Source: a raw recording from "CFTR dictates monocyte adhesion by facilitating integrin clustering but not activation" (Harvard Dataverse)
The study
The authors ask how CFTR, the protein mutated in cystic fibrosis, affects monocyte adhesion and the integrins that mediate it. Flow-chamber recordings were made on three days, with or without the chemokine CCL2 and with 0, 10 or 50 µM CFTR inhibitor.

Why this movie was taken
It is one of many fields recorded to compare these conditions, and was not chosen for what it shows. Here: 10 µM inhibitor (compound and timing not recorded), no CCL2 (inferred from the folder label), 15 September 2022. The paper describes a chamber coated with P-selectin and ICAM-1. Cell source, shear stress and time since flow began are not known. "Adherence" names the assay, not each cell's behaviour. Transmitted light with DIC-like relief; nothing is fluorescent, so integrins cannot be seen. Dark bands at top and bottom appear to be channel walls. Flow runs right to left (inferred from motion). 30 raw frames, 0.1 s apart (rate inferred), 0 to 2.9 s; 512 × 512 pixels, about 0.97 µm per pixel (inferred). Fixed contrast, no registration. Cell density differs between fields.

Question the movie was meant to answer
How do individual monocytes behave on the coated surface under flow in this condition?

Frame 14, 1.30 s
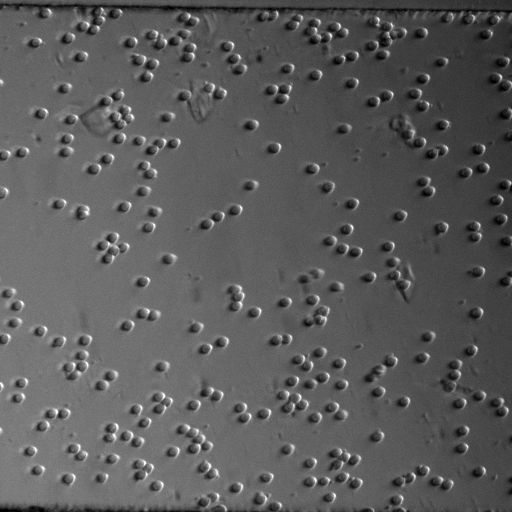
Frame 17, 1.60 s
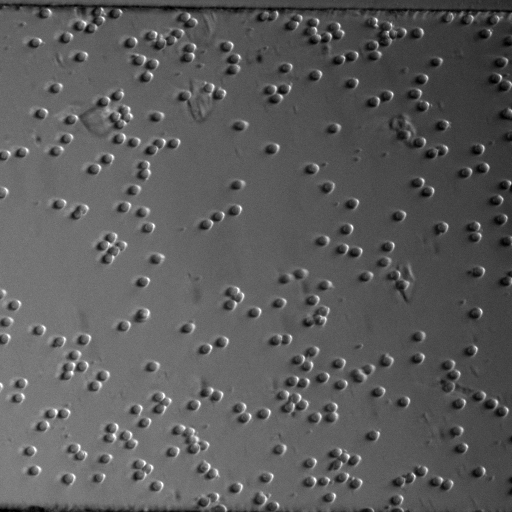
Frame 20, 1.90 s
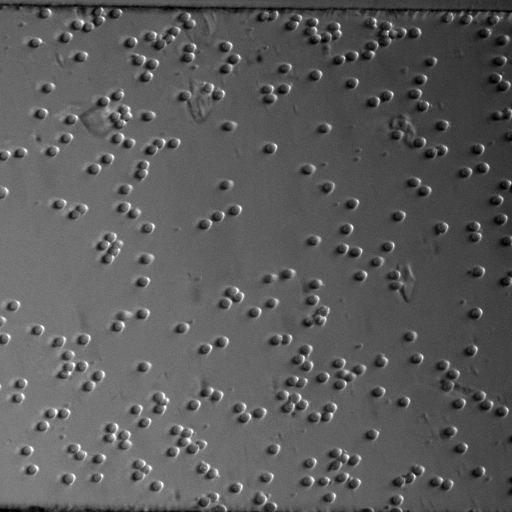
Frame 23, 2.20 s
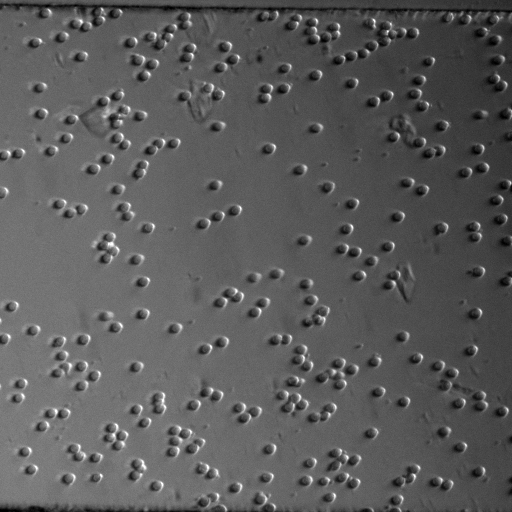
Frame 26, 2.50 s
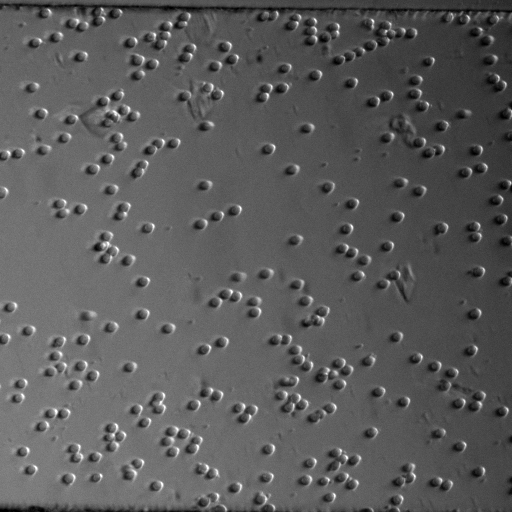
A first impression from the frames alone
Movers crossing a held monocyte come out blurred and faster, in one case after a dwell beside it, as if the held cell were a launch ramp. Seen: the first mover overlaps a held cell at about 1.6 s and emerges blurred, rising from about 38 to nearly 60 µm/s. On the right, a mover closes on another held cell by 1.6 s and barely advances for about half a second. It then overlaps that cell near 2.3-2.4 s, and a blurred cell leaves downstream at about 50 µm/s, while the held cell keeps its place. The earlier notes treat the second event only as a blurred cell leaving its partner. If the staller and the leaver are the same cell, which I infer through the overlap, the sequence is stall, climb, lift-off. Inference: in shear flow a cell pushed against a fixed obstacle can roll up over it into faster fluid. Crowding could then remove cells from the surface, opposite to the secondary capture usually described for leukocytes. Two cases are few.

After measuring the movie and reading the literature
Moving monocytes sometimes pass over held ones, faster
Two moving white blood cells passed across a stuck one and left faster than they came, one clearly and one slightly, but in another recording crossings ended with the moving cell being caught, so a stuck cell is not in general a launch ramp.

What cannot be settled comes first. Height was not measured, no bead control exists, and the blur test that the ramp idea needs came out weak. With touching neighbours excluded, the second mover's edges were about as soft just before contact as after it, although its bright rim looks broader afterwards by eye. My earlier numbers for a sharp-to-blurred change were inflated by neighbours.

What is seen: in 2 of 2 reported events a moving monocyte overlaps a held one, the held one keeps its place, and a cell leaves faster. In the second event the mover arrives at 23-24 µm/s, crawls at 7.6 for about half a second, crosses, and leaves at 55. The path is continuous, and the held cell has the same position and image as before (0.996, against 0.92-0.93 for the mover). So staller and leaver are very probably one cell. In the first event the mover was already soft, had been moving at 53 µm/s, slowed to 37, and left near 60. That is a weak case.

Is the gain unusual? None of 22 movers with no near neighbour gained as much as event 2, but 4 of them rose at least 1.5-fold without meeting anyone, and two of these also softened. Of five contacts with a measurable exit, four left faster and one slower, while most of 25 candidate approaches slowed, stopped or only passed close by. Exits exist only for cells that did not stop, so four of five is a selected figure. One member of a moving pair sped up about sixfold with no held cell.

Other movies go against a general rule. None of five showed lift-off, though the search was incomplete because the tracker misses fast streaked cells. In a sister field with the same inhibitor dose, one fast streaked cell crossed a held cell and was caught, in focus, just downstream; another passed a neighbour and also came to focus downstream. That is the familiar capture outcome.

The simplest account is passive: a cell pushed by flow passes over or around an obstacle and may then be caught or carried on. Bond release alone could explain much of the speed gain. Faster isolated cells are softer overall, which fits height but does not prove it here. Clearing of the surface by crowding is untested, and nothing bears on CFTR, since no condition effect was measured.

The source paper could not be read. The nearest paper opened, PMC3281875, describes collision, a brief out-of-plane stage and downstream capture on a held neutrophil. What remains new is one well-tracked stall followed by a faster exit.

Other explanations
1. Swap (held cell ejected): about 3% in event 2 (position and image match); about 7% in event 1, where image matching does not discriminate (0.978 against 0.970).
2. Mover already high before contact: supported for event 1; possible for event 2, whose mover was softer than the held cell in frames 12-15. About 60% for event 1, 25% for event 2.
3. Bond release after a delay, without climbing: gives speed without needing height; fits the 2 moderate exits and cannot be excluded in event 2 now that the measured blur change is small. About 30%.
4. Rotation of a temporary pair: seen-compatible in track 233; overlaps with climbing; about 20% as contributor.
5. Secondary capture as the usual result of crossing: 2 crossings in field 4. It competes with the general claim, not with event 2 itself.
6. Projection, motion blur and neighbour contamination: see tried_and_rejected.

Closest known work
PMC3281875 (opened, passages read): a tumour cell approaches, collides with, briefly aggregates with, adheres beside and detaches from a held neutrophil; during the aggregate the two are not in one plane; capture is on the downstream side. Same: collision with a held cell near a wall, out-of-plane stage, downstream capture as in field 4. Differs: two cell types, side-view flow measurement, wall shear about 44 per s or more (ours unknown), no stated faster exit. Left as new: one stall-then-faster crossing between monocytes.
PMC4569560, PMC4928115, PMC13685610: abstracts in search results only, not opened; models of tumour cell-neutrophil adhesion, forward jumps on tether breakage, and a later integrin-clustering study. Other literature on secondary capture is recalled, not tested; searches 15, 24-26, 31-33 and 35 found no direct report of this sequence.

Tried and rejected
Tests needed and not possible: height (z imaging or holography), inert beads, longer follow-up, known shear. Test that failed: neighbour-free sharpness before and after event 2 shows little change; my earlier figure of 0.40 to 0.22 is withdrawn. The first score (contrast ratio) was unusable. Outcomes of the 25 were judged by eye once, without blinding, so no fractions are claimed.
Projection: overlap in a top view cannot tell over from partly beside, and merged images hide which cell is which; position, image match and continuity reduce this for event 2. DIC-like relief mixes overlapping edges, so sharpness inside overlaps is not used. Motion blur: exposure is unknown; track 277 is sharp at similar speed, so it is not the sole cause. Averaging and excerpting: raw frames were used for images; kymographs average 12-14 rows; both events were picked by the first reader for looking striking.

